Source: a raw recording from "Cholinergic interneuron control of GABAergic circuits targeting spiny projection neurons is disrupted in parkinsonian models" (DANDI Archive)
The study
The authors ask how striatal cholinergic interneurons, which release acetylcholine, act through GABAergic interneurons on spiny projection neurons, in healthy mice and Parkinson's disease models.

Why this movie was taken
It is one of many repeated trials made to measure electrically evoked acetylcholine release in control and Parkinson's-model mice; it was not chosen for what it shows. It is from a model mouse (male C57BL/6, keyword dopamine depletion; mouse 2 of its group, slice 1, field 4, trial 3), in a live 280 µm sagittal slice. Two-photon imaging (920 nm) of GRAB-ACh3.0, a membrane sensor that brightens when it binds extracellular acetylcholine. Left: fluorescence, fixed contrast. Right: dF/F against the 3 s before the pulse, from -20% (black) to +150% (white). The scanned disc is 50 µm across; black corners and central dot are unscanned. The clip has 212 frames over 0-10.84 s (about 19.5 per s). One electrical pulse is logged at 4.95 s, from a bipolar electrode outside the field. Frames are smoothed over three frames (1-2-1) and in space, so onsets blur slightly; fine flicker is photon noise. Motion and bleaching are not corrected. No structures are labelled.

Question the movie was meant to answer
Does the acetylcholine signal change around a single electrical pulse, and if so when, where, how much and for how long?

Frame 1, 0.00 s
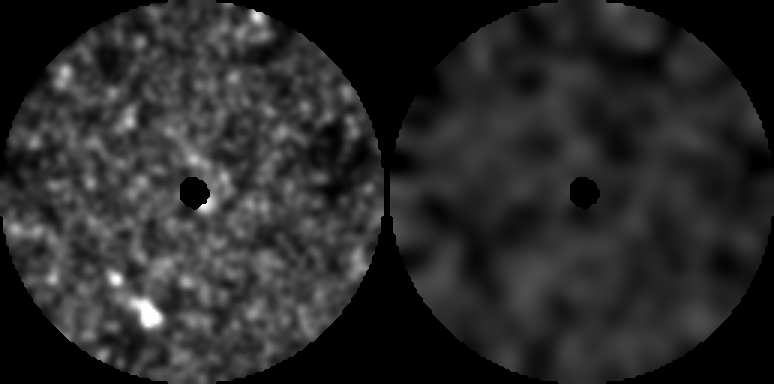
This is striatal neuropil, a mesh of spiny projection neuron dendrites, interneuron processes and incoming axons. Cholinergic interneurons are a small fraction of striatal neurons, but their extensive axons give the striatum one of the highest acetylcholine contents in the brain (PMC8878708). In other slice work they fire spontaneously, acetylcholinesterase clears their transmitter rapidly, and muscarinic autoreceptors restrain release. Dopamine normally also restrains them through D2 receptors, so its depletion in this model mouse could alter release, although reported changes in striatal acetylcholine go in either direction (PMC11578179). GRAB-ACh3.0, built on a muscarinic receptor, reports acetylcholine reaching the outer face of labelled membranes. The coming pulse should fire nearby cholinergic axons together, testing how much they release and how long the transmitter lasts. It may also recruit other fibres, such as glutamatergic ones.

For now the tissue is unstimulated, nearly 5 s before the pulse. Sensor-bearing membrane fills the field as fine, grainy fluorescence, consistent with thin intermingled processes. Darker patches are probably somata or other profiles with little sensor, and the few intense spots could be sensor-rich structures or autofluorescent deposits. The dF/F sits about 6-7% above its reference window, broadly across the field, with mottling that photon noise can explain, so no release event stands out. Steady acetylcholine from spontaneous firing may be present, but a single level cannot separate it from sensor that has yet to bleach.

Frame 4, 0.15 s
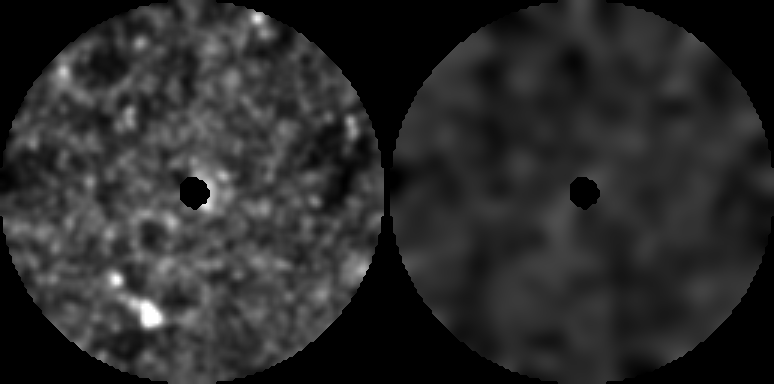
The resting slice holds steady, with no acetylcholine release event standing out in these 150 ms. The GRAB-ACh3.0 dF/F stays about 6-8% above its reference window across the neuropil, changing by less than 2 points between frames, and its faint patches, including one beside the unscanned centre, are no stronger than the flicker between neighbouring frames. That argues against a large, synchronous release by the cholinergic axons here, but not against small, asynchronous release. In other slice work these interneurons fire at only a few spikes per second, so so short a window might hold few or no spikes from any one cell.

Several sensor-poor profiles, roughly 4-7 µm across, now stand out more clearly from the mesh. They are probably thick dendrites, edges of somata or small vessels, where little labelled membrane crosses the focal plane. Their sharper outlines mainly reflect lower noise than in the first frame, not acetylcholine. The intense spots hold their shape and position, which fits fixed structures but does not identify them.

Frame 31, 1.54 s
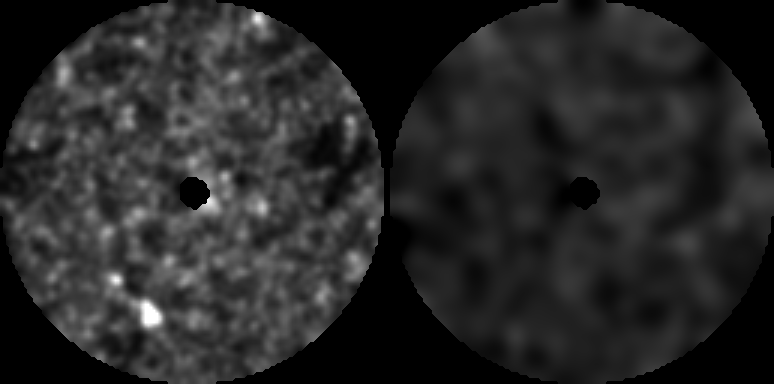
The slice stays at rest, and still no acetylcholine release event rises above the noise. This 1.4 s window is more informative than the last: at the few spikes per second typical of cholinergic interneurons in other slices, each active cell should have fired several times. Yet GRAB-ACh3.0 shows no transient, and its faint patches appear and vanish in different places instead of recurring at one site or spreading. Ongoing release is therefore probably absent, or too small, unsynchronised and quickly cleared by acetylcholinesterase to detect here. This cannot separate silent axons from a steady tone, nor show what dopamine depletion did to either.

What does change is slow: the field loses about 4 points of dF/F, from roughly 7% to 3%, smoothly and almost everywhere. Sensor bleaching under the laser is the simplest cause, although a falling acetylcholine tone would look similar. The bright spots and the larger sensor-poor profiles keep their positions, so the tissue has not moved grossly. Some smaller profiles have lost the sharp outlines noted at 0.15 s, which supports noise as the cause.

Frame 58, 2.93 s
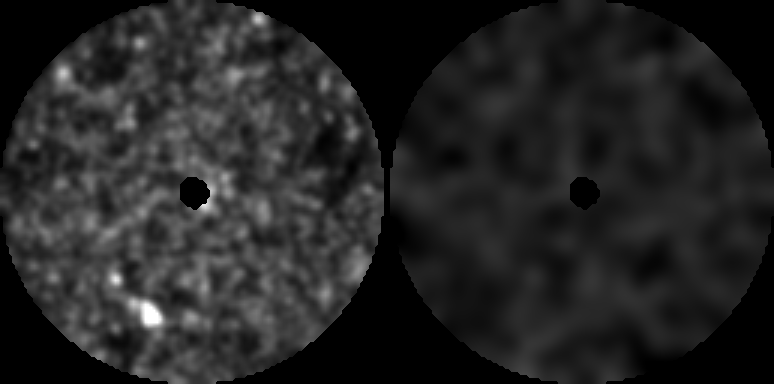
The slice remains at rest, and the cholinergic axons show no release that stands out from noise. The strongest candidate in these frames is a patch of raised GRAB-ACh3.0 dF/F near 2.67 s, about 30% and a few micrometres across, next to the large sensor-poor profile. It is absent at 2.47 s and gone by 2.93 s, and a patch at 2.00 s, about as strong, lies at a different site. A brief local release that acetylcholinesterase cleared quickly could look like this, but both stand no further above local noise than the strongest patch in an ordinary resting frame, so neither counts as an event.

From about 1.95 s the slice is inside the window that defines its own dF/F baseline, so an average near zero is now built in. Against that reference the first frames sat about 7% higher, and the field has declined smoothly ever since, at a slowing pace. The brightest fixed spot has dimmed too, so bleaching is a likelier cause than a loss of acetylcholine tone. The bright deposits or processes and the larger sensor-poor profiles stay in place, giving a stable reference for the pulse.

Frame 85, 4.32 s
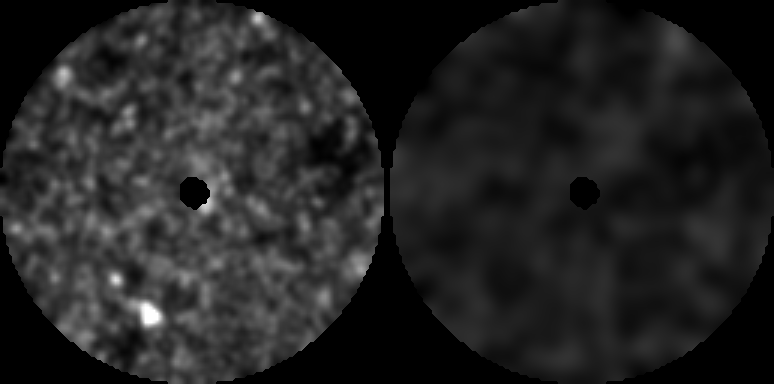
The slice is still at rest about 0.6 s before the pulse, and the cholinergic axons here show no detectable synchronous release. GRAB-ACh3.0 dF/F stays near zero across the neuropil. Faint patches near the edge of the field and beside the centre at 4.32 s do not match those at 4.11 s or 3.85 s, so they look like noise rather than repeated release from one varicosity.

Because this whole interval lies inside the baseline window, a flat average says little, but the lack of any brief, field-wide rise is still informative. Spontaneous spikes in neighbouring interneurons are probably not aligned tightly enough to produce a visible transient, or the tissue clears what they release too quickly. A broad rise locked to the pulse would therefore be hard to attribute to ongoing activity. The sensor-poor profiles and bright spots hold their places, so gross tissue movement should not mimic one.

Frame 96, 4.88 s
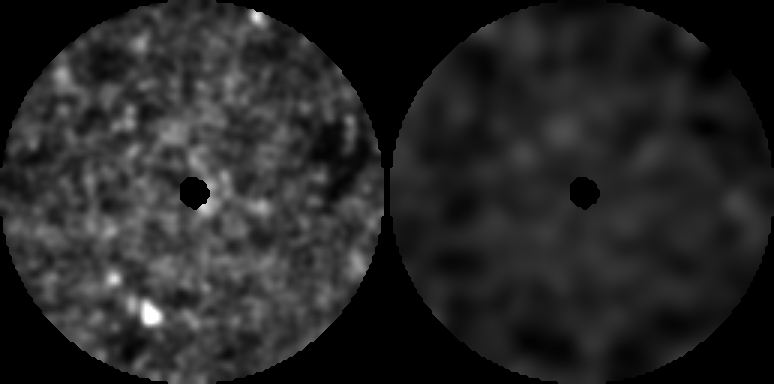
The slice stays quiet until the last moments before the pulse, then shows the first trace of acetylcholine release. Through 4.83 s the neuropil stays at its resting level, and the faint GRAB-ACh3.0 patches keep changing place, as noise would.

At 4.88 s dF/F rises by about 10 points across the central part of the field, some ten times the resting frame-to-frame variation of that area, with small patches near 25%; the rim does not change. This small lift is therefore unlikely to be noise. Cholinergic axons need not have released early: the three-frame smoothing mixes in a quarter of the next frame, whose scan can include the pulse at 4.95 s. Other fields recorded with the same timing, in control and model mice, show the same lift in the centre alone, which fits scan order and smoothing better than spontaneous release just before the pulse. A true evoked response should grow and reach the rim within the next frame or two.

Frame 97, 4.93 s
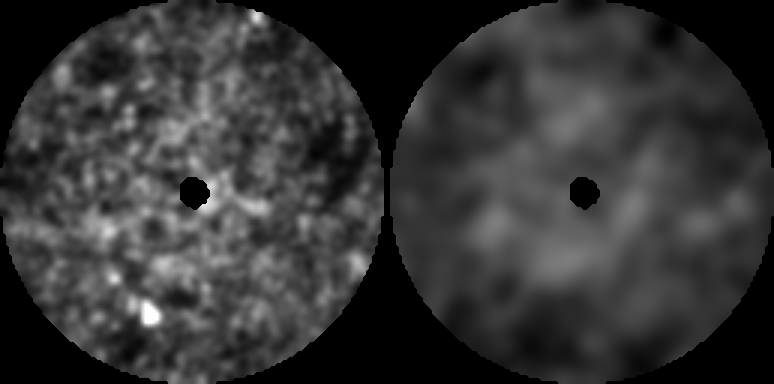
The cholinergic axons have now probably fired to the pulse and begun releasing acetylcholine. GRAB-ACh3.0 dF/F climbs within one frame to about 20% on average, well beyond the earlier flicker: near 40% around the centre, but only about 10% toward the rim, with patches near 50-60%. The growth expected of an evoked response is therefore happening, and a patch near the centre present at 4.88 s has strengthened in place.

Such a broad rise fits many varicosities releasing together, with their transmitter overlapping before acetylcholinesterase removes it. Direct excitation of cholinergic axons is the simplest cause; release driven through glutamatergic fibres cannot be excluded. The label slightly precedes the logged pulse, but the scan duration and three-frame smoothing can account for that.

The patches may mark clustered release sites, uneven sensor or noise. The lag at the rim is probably scan order, not acetylcholine spreading outward: fields from other mice, in different tissue but with the same pulse timing, show the same centre-before-rim onset.

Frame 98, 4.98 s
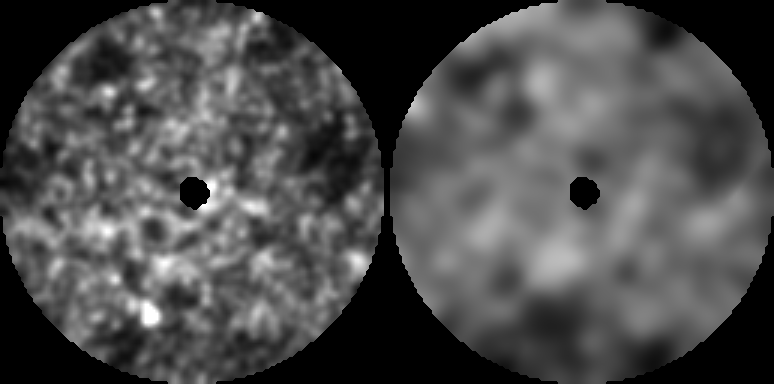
The evoked acetylcholine release is now unmistakable and still building. Within one frame, GRAB-ACh3.0 dF/F more than doubles to about 50% across most of the neuropil, with patches near 100%. Many cholinergic varicosities have probably released together, so transmitter is binding sensor faster than acetylcholinesterase can lower the signal. Sensor kinetics and frame smoothing also shape this rise, so it is not the time course of release itself.

The rim still lags, at about 40% against 65% around the centre, roughly where the centre stood one frame ago. A delay of about one scan fits near-synchronous release sampled in scan order better than acetylcholine spreading from the centre. Several patches strengthen where they were at 4.93 s, favouring uneven release or sensor over pure noise, although smoothing makes neighbouring frames share data.

Several sensor-poor profiles respond weakly, as expected where little labelled membrane is in focus. The most intense spot also rises by only about 10%, so it is more likely an autofluorescent deposit than responsive sensor-rich membrane.

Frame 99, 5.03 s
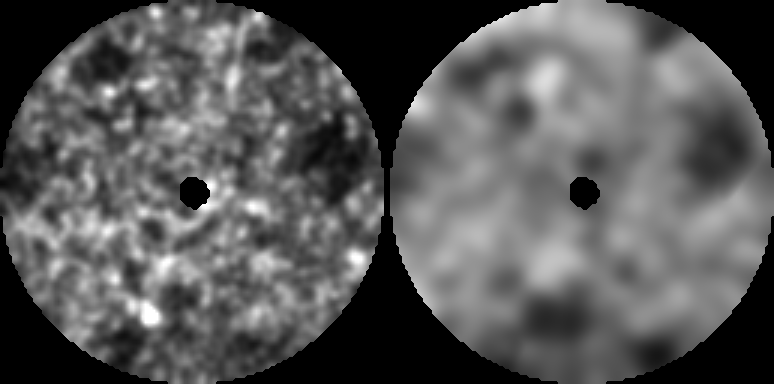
The evoked acetylcholine signal is still rising but slowing, as expected when the synchronous release is largely over and clearance begins to catch up. GRAB-ACh3.0 dF/F across most of the neuropil gains only about 10-15 percentage points, to very roughly 65-70%, against some 25-30 in the previous frame. Sensor binding kinetics and the three-frame smoothing could also produce this slowing, so it does not show when the axons stopped releasing.

The response is becoming more even as weaker neuropil fills in, including near the rim. A patch between the centre and the rim strengthens to about 100% and another below the centre persists, whereas a streak beside the centre fades into its surroundings; only some patches therefore look like stable differences in release or sensor.

The large sensor-poor profile near the rim, about 8-9 µm across, stays near 10-15% while its surroundings rise. Probably a soma or vessel, it has little responsive membrane in focus, which argues against a field-wide brightness artefact.

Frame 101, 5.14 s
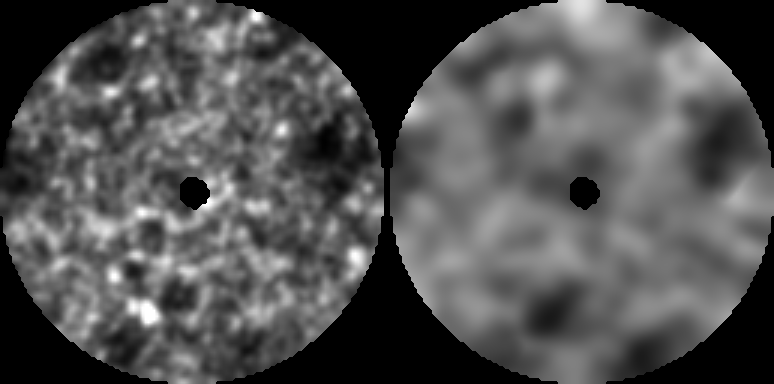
The evoked acetylcholine signal has passed its peak and is beginning to fall. GRAB-ACh3.0 dF/F holds near 65% across most of the neuropil at 5.09 s, then eases to very roughly 55% by 5.14 s, so the maximum came about 0.1 s after the logged pulse. Acetylcholinesterase and dilution have probably begun to outpace any remaining release, as expected from one brief volley. Free acetylcholine may be falling faster than this, because the sensor must also release what it has bound; a late tail of release cannot be excluded.

The fall is uneven. Neuropil around the centre dims, and the strong patch between centre and rim weakens in place but stays brightest locally, supporting a lasting local difference in release or sensor. A few rim areas hold or brighten slightly, but these are isolated and close to noise, so they do not show acetylcholine spreading outward. The sensor-poor profiles still respond weakly.

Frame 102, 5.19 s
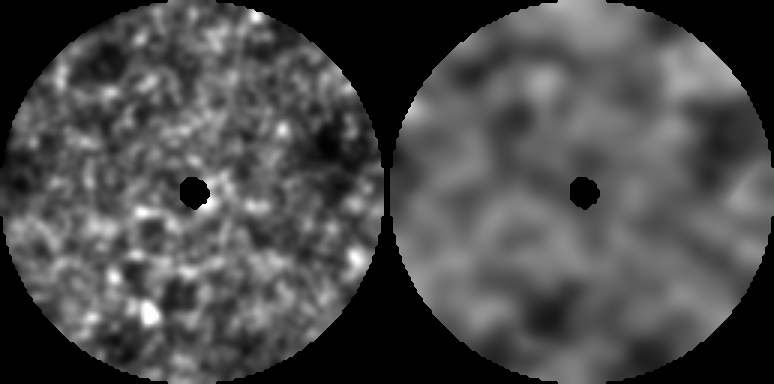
Acetylcholine clearance is now ahead of release, and the evoked signal falls for a second frame. GRAB-ACh3.0 dF/F across most of the neuropil eases from about 55% to very roughly 45-50%, a much slower change than the climb of some 25-30 points per frame. That asymmetry fits a brief synchronous volley followed by removal through acetylcholinesterase and dilution, with sensor unbinding probably slowing what we see. Two frames are too few for a decay constant, and weak continuing release could also stretch the fall.

The drop is shared by areas of high and low response, so the tissue is losing signal broadly rather than passing it outward. The strong patch between centre and rim dims from about 105% to 90% but remains a local maximum, again favouring a stable difference in release or sensor. A bright rim area that seemed to hold at 5.14 s has now faded clearly, supporting noise over a delayed, spreading wave.

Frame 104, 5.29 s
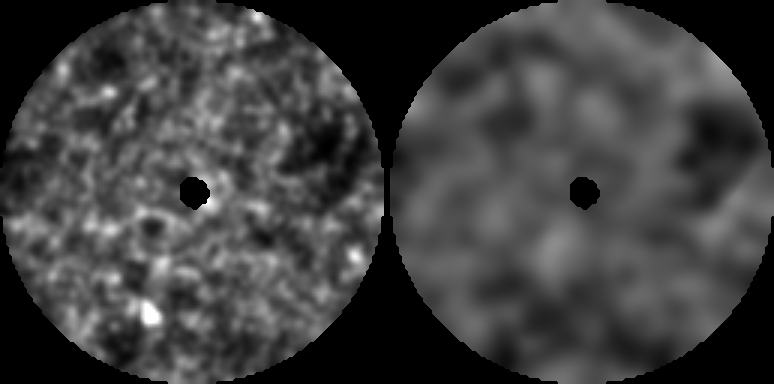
The neuropil keeps clearing the evoked acetylcholine, and the signal is now down to roughly half its peak. Across most of the field, GRAB-ACh3.0 dF/F falls from about 47% through some 39% at 5.24 s to about 34%, with no second rise. From the maximum near 65% at 5.03 s, that puts the half-fall at close to 0.3 s after the peak. In other striatal slice work a drug that inhibits acetylcholinesterase lengthened the decay of one-pulse GRAB-ACh3.0 signals without changing their peak (PMC13449880), so enzyme clearance probably sets much of this pace. Because sensor unbinding also contributes, free acetylcholine has probably dropped faster. The smooth fall gives no sign of a second synchronous volley, though weak asynchronous release could be hidden in it.

The fall is broad but not uniform. A patch below the centre, seen during the rise, holds near 60-70% while its surroundings dim. It could mark slower local clearance or more release, but it is a few micrometres wide and close to noise. The large sensor-poor profile near the rim is back near baseline. One trial cannot show whether dopamine depletion altered this decay.

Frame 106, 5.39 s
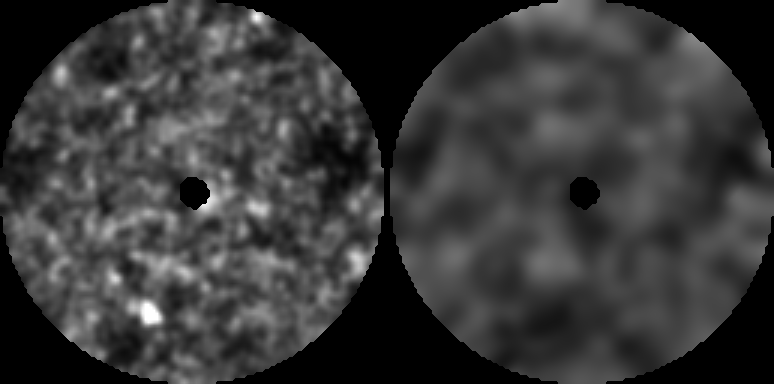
Acetylcholine clearance continues, and its pace is easing as the evoked signal shrinks. Across most of the neuropil, GRAB-ACh3.0 dF/F slips from very roughly 35% through 30% to 25%, about 5 points per frame against 8-10 just after the peak. Loss in proportion to what remains is expected when acetylcholinesterase and dilution remove transmitter with little new release. From the plateau, this gives an apparent decay constant near 0.3 s, still partly set by sensor unbinding.

The patch below the centre fades in place to about 45-50% and stays above its surroundings by roughly the same ratio. That weakens slower local clearance as its cause and favours more release or responsive sensor there, although noise remains possible. The large sensor-poor profile now contrasts less with its neighbours, mainly because they have dimmed; its own small brightening is within flicker. The signal is still above rest, so recovery is incomplete.

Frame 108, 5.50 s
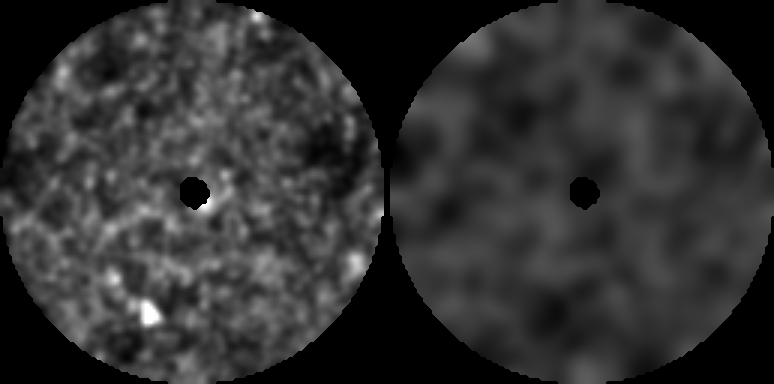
The neuropil is still clearing the evoked acetylcholine, and what remains is now small enough for noise to shape the local pattern. Across most of the field, GRAB-ACh3.0 dF/F slips from about 23% through 19% to 15%. An apparent decay constant near 0.3 s predicts about that, so the decline still fits removal by acetylcholinesterase and dilution, slowed by sensor unbinding, with no second volley needed. The average remains above rest, so recovery is incomplete about 0.55 s after the pulse.

The patch below the centre is harder to see, at about 23% where the field is at 15%. That ratio, near 1.5, matches its ratio at the peak, so it fits a lasting local difference in release or sensor response fading with the rest; the higher ratio of the last few frames lies within noise. The field-wide map still resembles the one at the peak, which favours stable differences between sites over random mottling. A small rim patch brightens over the last two frames while the tissue around it stays dim; it is isolated and at the scan edge, so it is not convincing evidence of late release.

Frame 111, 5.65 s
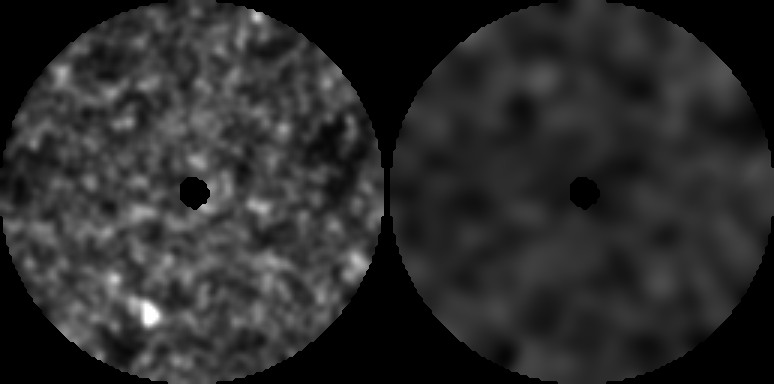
The neuropil has cleared most of the evoked acetylcholine and is approaching rest. GRAB-ACh3.0 dF/F across most of the field sinks from about 15% to 8% by 5.65 s, some 0.7 s after the pulse. A decay constant near 0.3 s predicts about this, so one brief volley followed by removal, seen through sensor unbinding, still suffices. A small tail from asynchronous release or slow unbinding could be hidden at this level.

The rim patch that brightened by 5.50 s fades at once, supporting noise over late release. A patch a few micrometres wide between centre and rim stands out at about 30%. It is not a new site: it is where the response was strongest at the peak, near 120%, and it has stayed above its surroundings throughout the decay, so it probably marks tissue with more release or more responsive sensor. It does rise by roughly 14 points from 5.50 to 5.60 s while the field falls, but that is only about twice its resting variation, so a separate late release is not shown. The weakly responding spot beside it is bright at rest, so it is more likely an autofluorescent deposit than a sensor-poor profile.

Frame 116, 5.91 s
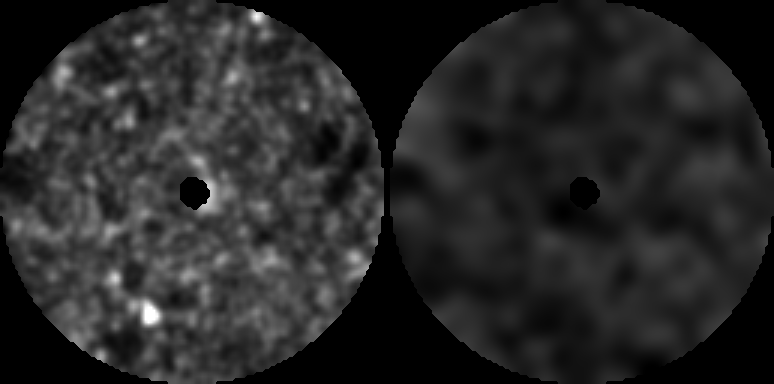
The neuropil has now cleared nearly all of the evoked acetylcholine, about 0.95 s after the pulse. GRAB-ACh3.0 dF/F across most of the field drifts from about 8% to 2%. Because slow drift had already taken the field to about 2% below zero just before the pulse, some 4 points of response remain, close to what the 0.3 s apparent decay constant predicts. One volley, removed by acetylcholinesterase and dilution and seen through sensor unbinding, still accounts for the time course, and full recovery is not yet shown.

The patch at the strongest responding site loses its distinct peak within a few frames and reaches the level of its surroundings, as expected if it was the tail of a stronger response plus noise, not continued release. Two brighter patches at the rim, one fading as the other appears, lie at the scan edge, and a neighbouring dim area dips below baseline for several frames. Such opposite changes fit noise or slight focus shift in weakly labelled tissue better than renewed release.

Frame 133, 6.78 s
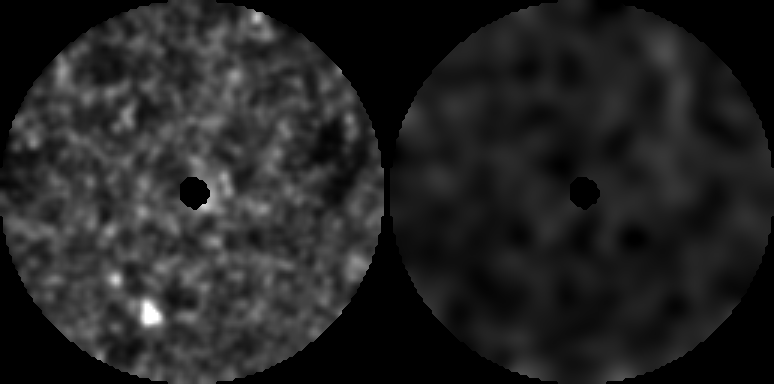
The neuropil has returned to its pre-pulse level, so the evoked acetylcholine transient is over. GRAB-ACh3.0 dF/F slips from about 2% at 5.91 s to -1% by 6.06 s, about where it stood just before the pulse, and then drifts to -2% by 6.78 s. One volley, then removal by acetylcholinesterase and dilution, accounts for the whole response. Measured against the slow downward drift, a residue of 1-2% may last until about 6.5 s, at the limit of what can be resolved.

The signal does not dip below that drift, but this says little about a pause in the cholinergic interneurons. In other slice work, a pause of about 0.6 s follows even a single spike evoked by thalamic fibres, and D2 receptors promote it (PMC12187130). A pause of that length would fall mostly beneath the decaying response. Resting tone may also be too small to see here, and this trial cannot attribute either to dopamine depletion.

No rebound release appears. Faint patches keep changing place, and a streak between centre and rim at 6.78 s, absent at 6.63 s, is within flicker.

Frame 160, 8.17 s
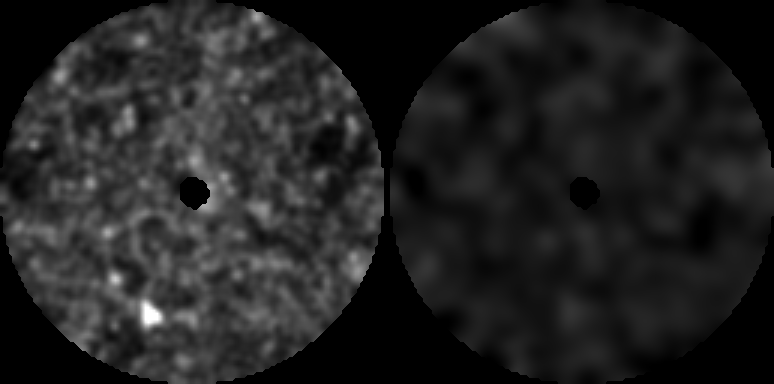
The neuropil stays at rest through 8.17 s, more than 3 s after the pulse, with no second wave of acetylcholine release. GRAB-ACh3.0 dF/F only drifts down smoothly, from about -2% to -4%, continuing the decline seen before the pulse. The streak seen at 6.78 s is gone by 7.24 s, and later faint patches change shape and place, so none counts as an event.

This quiet suggests that the single volley did not set off lasting, synchronised firing strong enough to detect here. Any rebound after a pause in the cholinergic interneurons was probably too weak or too poorly aligned to see. A return to the resting signal does not show that the terminals have recovered: vesicle refilling and autoreceptor inhibition are invisible without a second pulse.

A ring of labelled membrane around a sensor-poor interior, about 5 µm across, lies near the centre. Averaged over many frames it is the same before the pulse and now, so it is a real, fixed profile whose intermittent clarity is photon noise. It is far smaller than a cholinergic soma, about 15-25 µm (PMC8878708), and may be a thick dendrite or the cap of a smaller soma.

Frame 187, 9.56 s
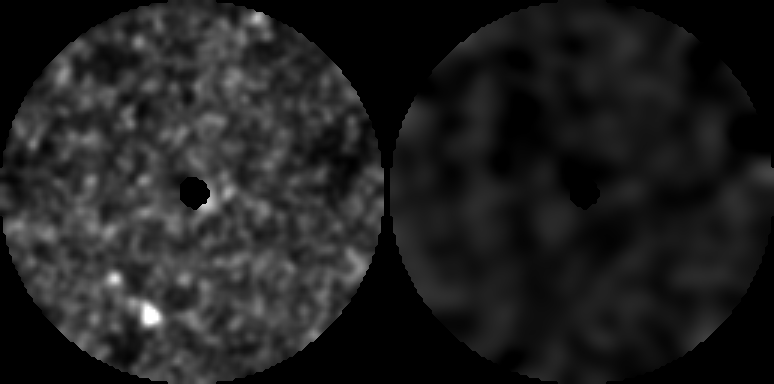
The neuropil stays at rest through 9.56 s, about 4.6 s after the pulse, with no renewed acetylcholine release. GRAB-ACh3.0 shows no transient, and its faint light and dark patches keep changing place. Cholinergic axons may still be firing spontaneously, but not synchronously enough to detect.

The field has drifted a little lower, to about -5 to -6% dF/F, on the slow decline that began in the first frames. Local dips beside the centre and at the rim at 9.56 s, absent at 9.35 s, are within flicker. The overall decline is probably bleaching: tissue that barely responded to the pulse, including the brightest fixed spot, has dimmed at least as much as tissue that responded strongly, whereas a falling acetylcholine tone should show most where the sensor responds. It is also too slow for a pause in the interneurons, which in other work lasts some hundreds of milliseconds and follows the burst closely. A small contribution from resting acetylcholine cannot be excluded.

The bright spots and the large sensor-poor profile hold their places, so gross movement is unlikely. The ring near the centre is hard to see in this single frame.

